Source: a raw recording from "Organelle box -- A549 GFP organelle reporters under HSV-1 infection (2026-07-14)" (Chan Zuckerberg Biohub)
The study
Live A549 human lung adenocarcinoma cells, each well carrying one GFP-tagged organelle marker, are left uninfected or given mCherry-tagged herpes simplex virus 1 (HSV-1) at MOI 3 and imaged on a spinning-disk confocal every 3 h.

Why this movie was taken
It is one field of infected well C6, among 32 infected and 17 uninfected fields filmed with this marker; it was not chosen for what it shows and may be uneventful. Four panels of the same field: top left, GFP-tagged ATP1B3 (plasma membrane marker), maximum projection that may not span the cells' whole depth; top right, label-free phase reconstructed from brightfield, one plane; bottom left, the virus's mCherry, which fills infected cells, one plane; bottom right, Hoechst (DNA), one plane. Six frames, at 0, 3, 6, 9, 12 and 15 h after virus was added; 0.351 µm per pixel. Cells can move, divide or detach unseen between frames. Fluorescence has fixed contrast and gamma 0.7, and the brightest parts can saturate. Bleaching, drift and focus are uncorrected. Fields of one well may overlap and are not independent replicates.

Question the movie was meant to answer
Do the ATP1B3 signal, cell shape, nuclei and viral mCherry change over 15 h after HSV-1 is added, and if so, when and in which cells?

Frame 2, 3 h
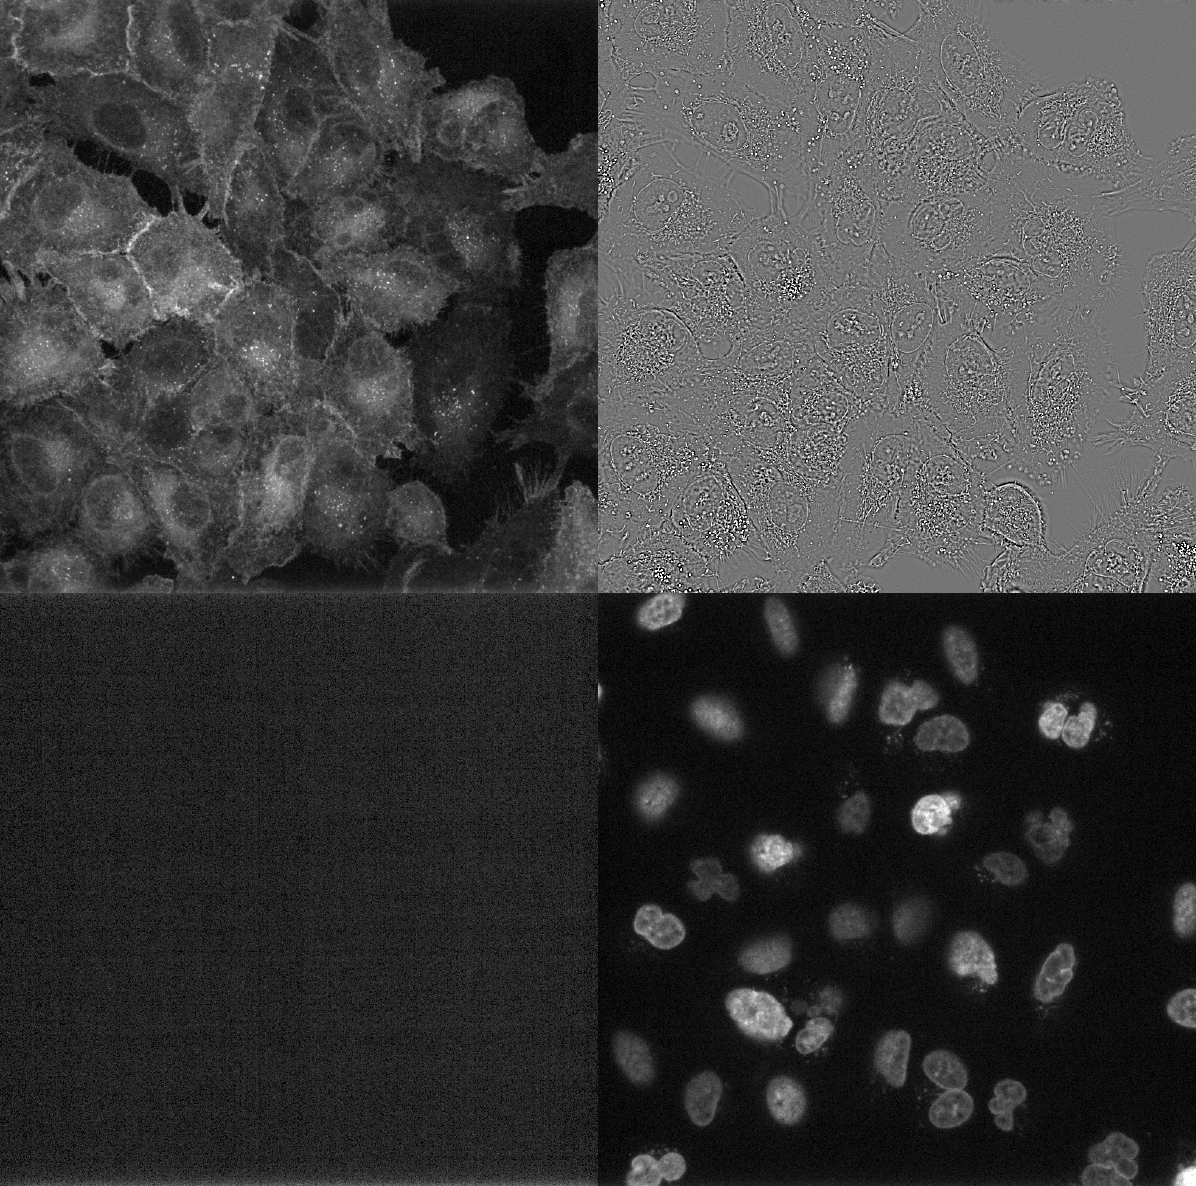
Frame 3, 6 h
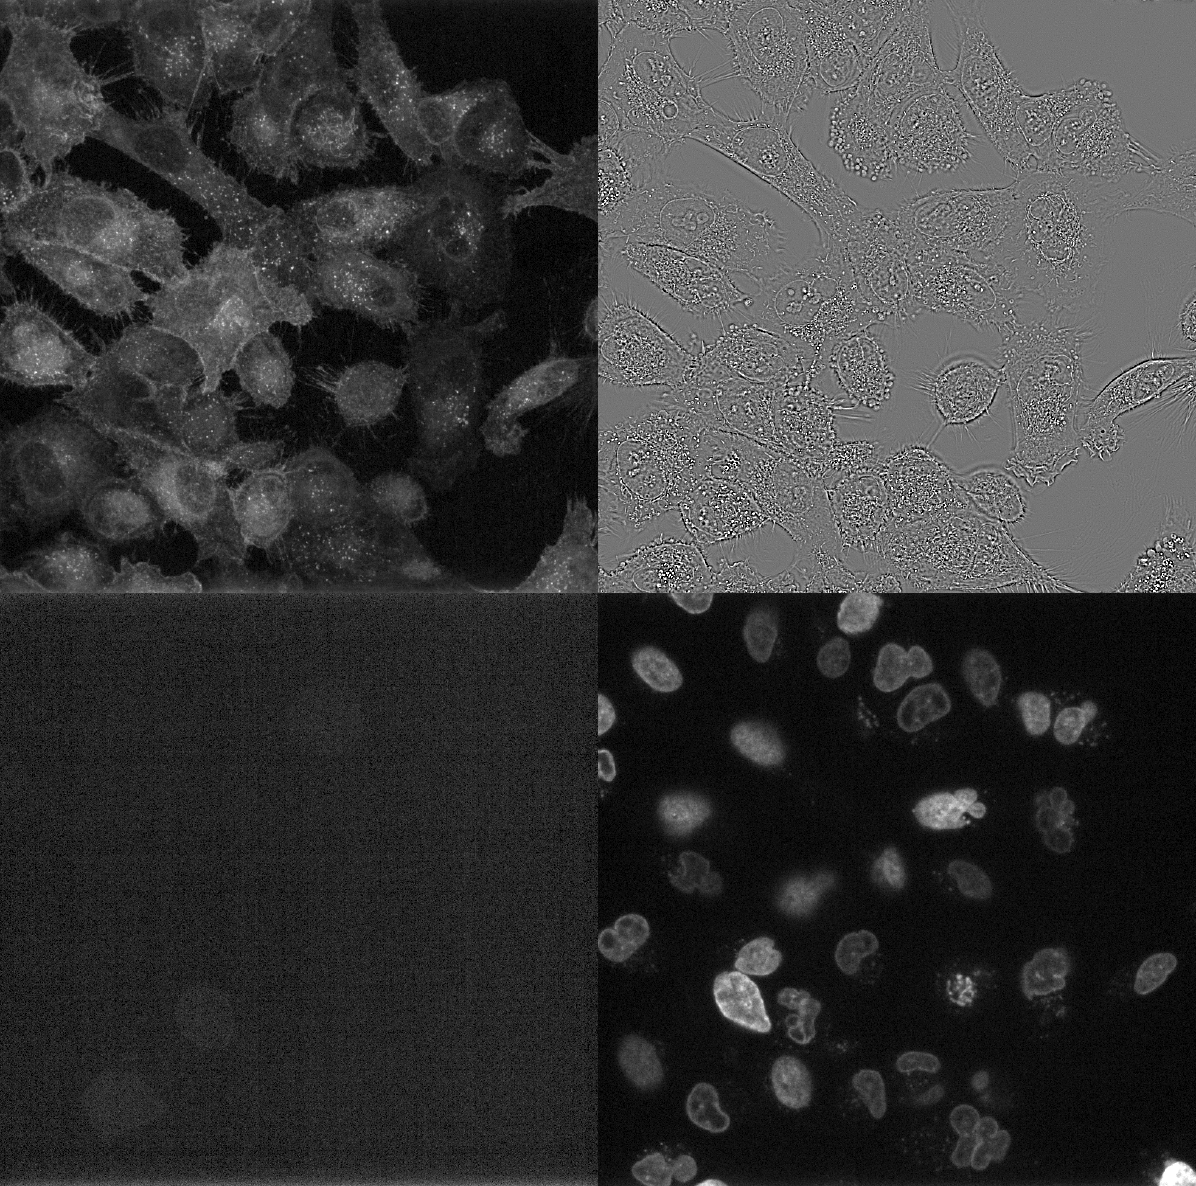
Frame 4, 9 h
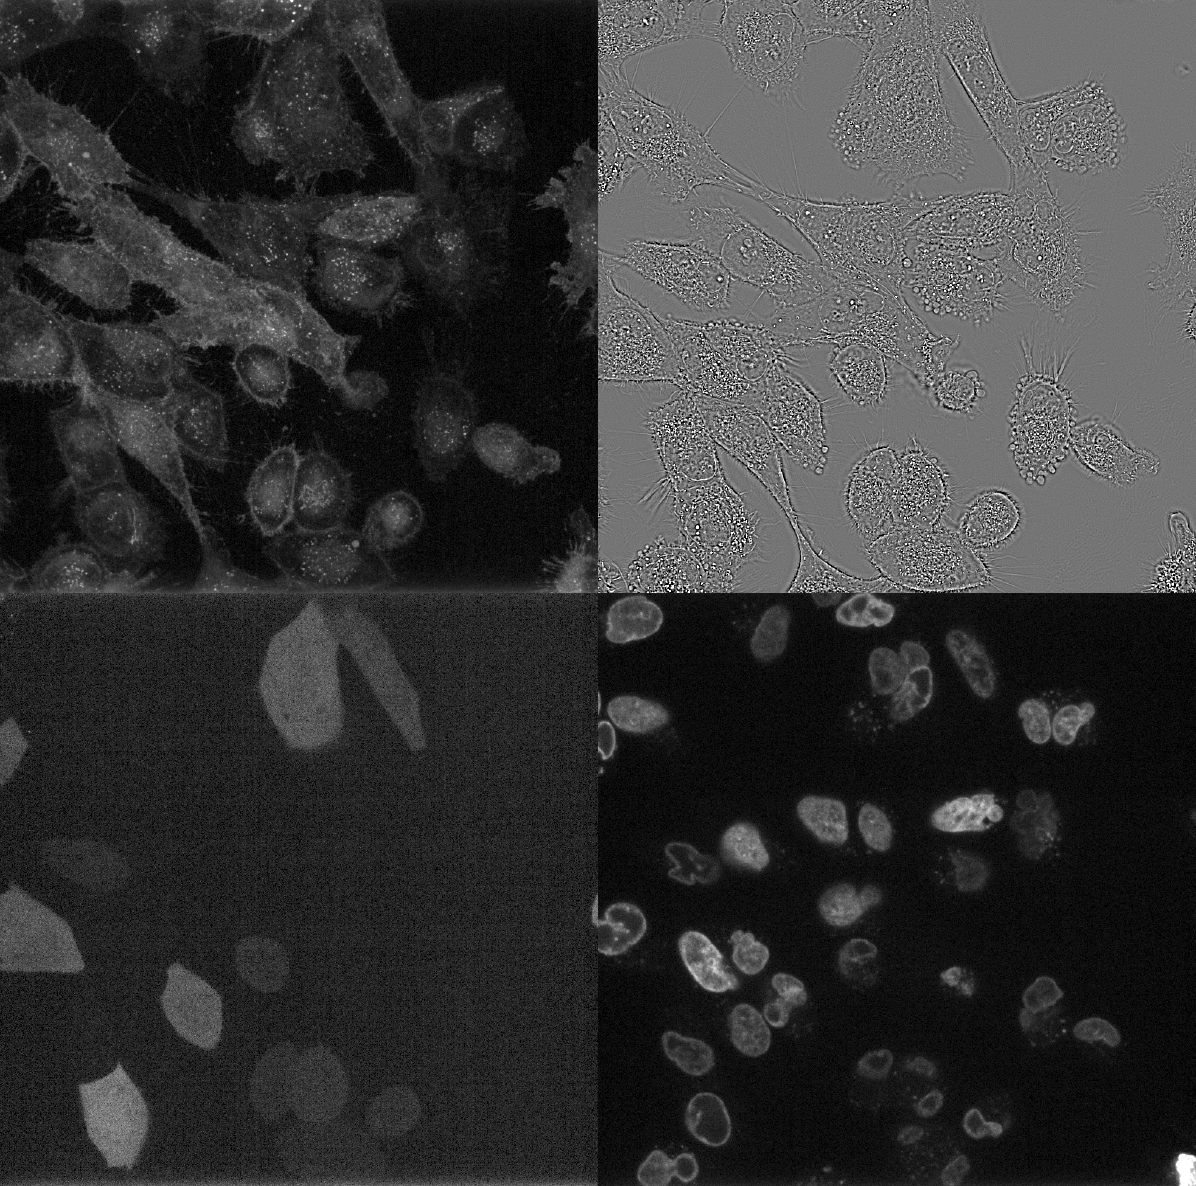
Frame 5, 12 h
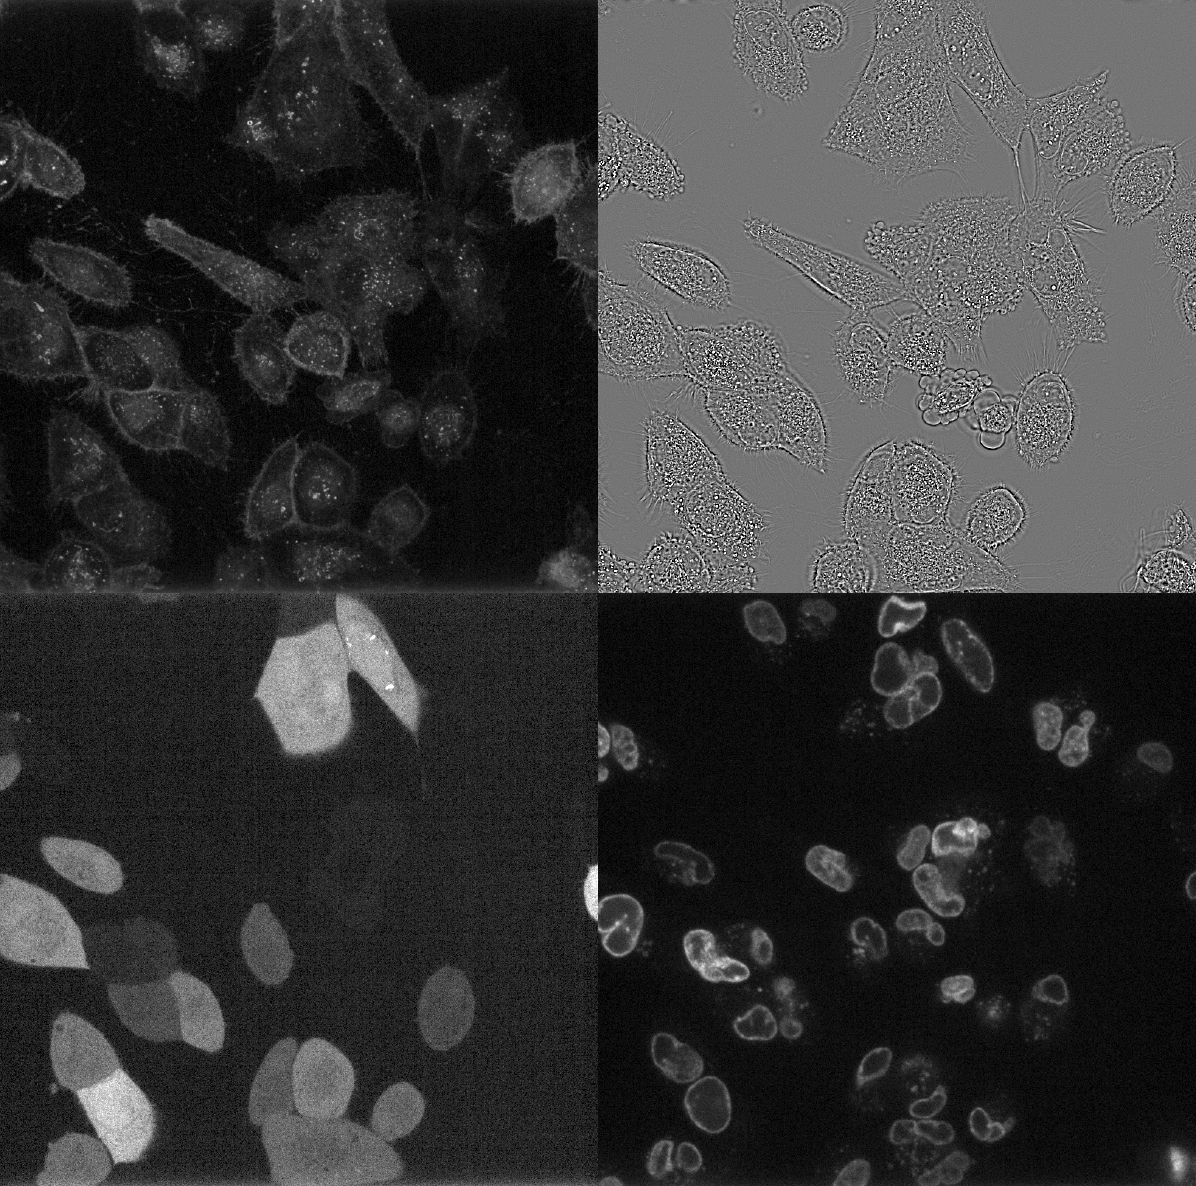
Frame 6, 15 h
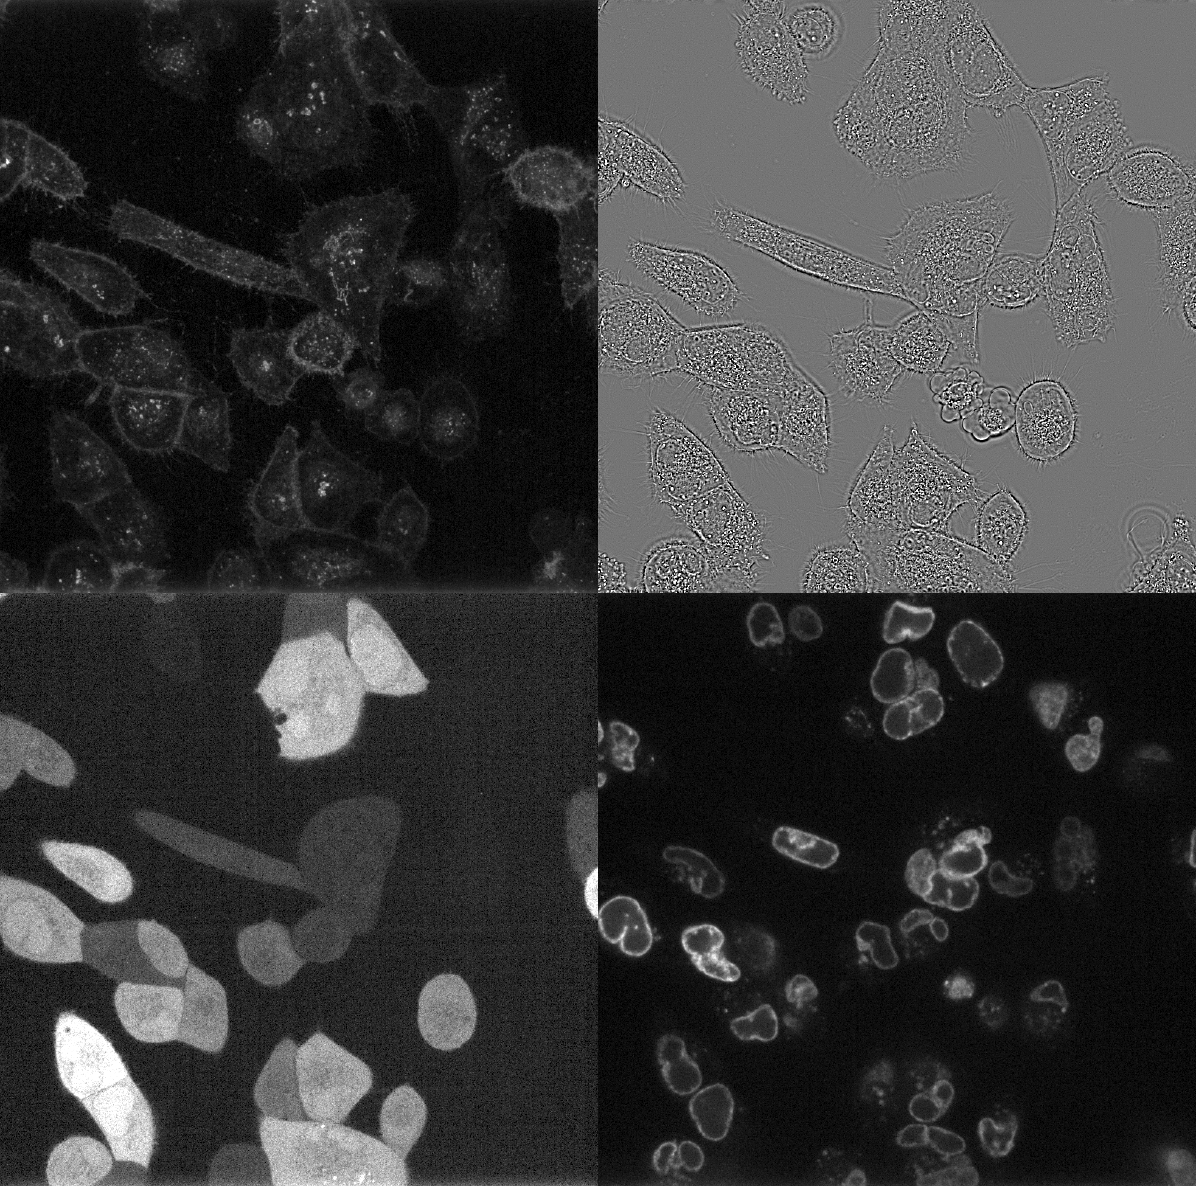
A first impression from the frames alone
The pump subunit ATP1B3 collects in tubular, worm-like structures beside the nucleus. Seen: round ATP1B3 puncta in the central group at 12 h give way to bright, elongated, partly branched structures next to the clustered nuclei at 15 h, just as its mCherry becomes clear. Similar tubules appear beside the nucleus in other early-positive cells. Two uninfected fields examined closely at 6 and 15 h showed round puncta or diffuse signal. Established: HSV-1 remodels endosomes and the Golgi in other cells. Inference: Na,K-ATPase β3 may be rerouted into recycling-endosome or Golgi-derived tubules, by retrieval from the surface or blocked export. The compartment's identity is unknown and few cells show it.

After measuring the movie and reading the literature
Pump-protein threads in infected cells, but also uninfected
A tagged sodium-pump subunit forms worm-like threads near the nucleus in about four cells or cell groups of three herpes-infected fields, but one cell in three uninfected fields has a similar cluster, so a viral cause is not shown.

Two results go against the first reader: a control cell has a similar structure, and no measurement I trust shows an excess with infection. The threads themselves are real in the images.

In this HSV-1-infected field, ATP1B3-GFP marks thin worm-like threads near nuclei at all three places named: a filament mesh in the upper cell at 6 h, a strand along the nuclear rim of the lower-left cell at 9 h, and a branched ladder among the clustered nuclei of the central group at 15 h. The central ridges reach about 16 µm. One worm is already there at 12 h. By eye and not blind, I count clear threads in 4 cells or groups across 3 infected fields (none clear in the third, C6_10), plus 2 meshes and 1 weak case. They last one or two frames. Three of the four are in mCherry-positive cells; the fourth is barely above background (38 vs 34). Six frames cannot fix the order.

In 3 control fields I found 1 comparable cell: B6_4 at 9 h, mCherry-negative, with a convoluted cluster of similar skeleton length (45 px), tighter and more bead-like, gone by 12 h. Another control has threads over one nucleus, more like envelope folds.

Raw ridge counts are higher in infected fields at 12-15 h, but the main field already had as many at 0 h (15, against 13 at 15 h), and a stricter detector overlaps between conditions. Detection is also biased: pasted tubule signal was recovered at 71-100% in infected frames and 12-57% in controls. Frequency is therefore open.

GFP is a maximum projection. It can lay surface folds, microvilli or membrane between apposed cells over the cell centre, and could have produced both meshes and perhaps the central ladder. It explains the lower-left and D6_4 threads less easily. Three-hourly sampling and by-eye choice of cells also limit the claim.

Best explanation, inferred: transient endosomal or Golgi-derived tubules, an ordinary membrane form made more visible in infected cells. Cause, compartment and origin (retrieval or blocked export) are untested; the needed stains, chase and z-stacks are not available here.

There is no source paper. The nearest work, PMC4345966, shows more Rab6 Golgi tubules in HSV-1-infected HeLa cells; PMC8262985 shows recycling-endosome tubules in infected, CHMP4C-depleted cells. What remains new is only the label, ATP1B3-GFP, in a few A549 cells. Blind scoring of the archive's 3D stacks at matched contrast would decide it.

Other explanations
1. A true virus-driven increase in ATP1B3 tubules, about 20%. For: 3 of the 4 clear examples are in mCherry-positive cells; ridge counts (skeleton at least 12 px, 12 and 15 h) were 8 and 13, 5 and 9, 11 and 12 in infected fields vs 1 and 1, 2 and 0, 5 and 3 in controls. Against: the main field already gave 15 such ridges at 0 h, before infection could act, and C6_10 gave 8, so the count mostly measures borders and puncta clusters; the stricter detector overlaps between conditions; detection is biased; a control example exists; one clear example is barely mCherry-positive. 2. Plasma-membrane folds, dorsal microvilli, or membrane left between apposed or fused cells, projected onto the cell centre, about 15%. For: both meshes spread over the cell body; the central ladder lies at the cleft between nuclei. Against: the lower-left and D6_4 12 h threads have no visible cleft. 3. Nuclear-envelope folds, about 3% as the general cause. For: fine GFP-Hoechst correlation 0.30 in the A6_4 cell; also positive, weakly, at D6_4 12 h (0.20) and the main 6 h mesh (0.12). Against: -0.18 central ladder, -0.06 lower-left squiggle; Hoechst is one plane. 4. Overlapping puncta or debris, about 2% for the best cases, though a fair account of many detector hits and possibly of part of the B6_4 cluster.

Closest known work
Nearest, PMC4345966 (passages opened): HSV-1 infection increases tubulation of GFP-Rab6 Golgi/TGN membranes in live HeLa cells; it also cites capsid wrapping by endocytic tubular membranes. Same: live infected cells, host-membrane tubules from near the nucleus. Differs: Rab6 in HeLa; no ATP1B3 in the passages read. PMC8262985 (passages opened): long thin transferrin-receptor tubules in about 25% of HSV-1-infected HeLa cells depleted of CHMP4C. Differs: needs the depletion; other cargo and cell. PMC7539533 (passages opened): plasma-membrane proteomics of HSV-1-infected HaCaT cells; word search found no ATP1B3, ATP1A1 or ATPase passage, tables not available. PMC11360054 (abstract opening only): Na,K-ATPase inhibitors and HSV-1. PMC8283768 and PMC7073107 (abstract openings only): pump beta-subunit endocytosis or ER retention in alveolar cells under high CO2. Left as new: only ATP1B3-GFP as the label seen in such threads, in a few A549 cells, not shown to be specific to infection.

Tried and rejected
Raw ridge counts as an infection test: rejected, because hits are mostly borders, filopodia and puncta clusters, the main field had 15 at 0 h vs 13 at 15 h, and spike-in recovery differs between conditions. Stricter detector at 6, 9, 12, 15 h: C6_3 7,8,17,16; C6_10 4,8,5,7; D6_4 18,12,16,14; controls 1,6,2,9; 3,6,6,15; 5,11,12,11; at 0 h it gave 23 in C6_3, more than at 15 h. It does not separate the conditions. Shuffled galleries: all 15 candidate-tubule picks in the first were infected, but picks include repeats of the same cells and puncta clusters and I already knew the fields; the balanced second gallery exposed the B6_4 control cell. Bright V-shaped and sausage-like control objects set aside as probable debris by eye. One spike-in run returned nothing and was rerun lighter, on 12 h frames only. Not done: fully blind whole-cell scoring, bead-chain simulation, alignment of every cell to mCherry onset. Four listed movies were not opened.

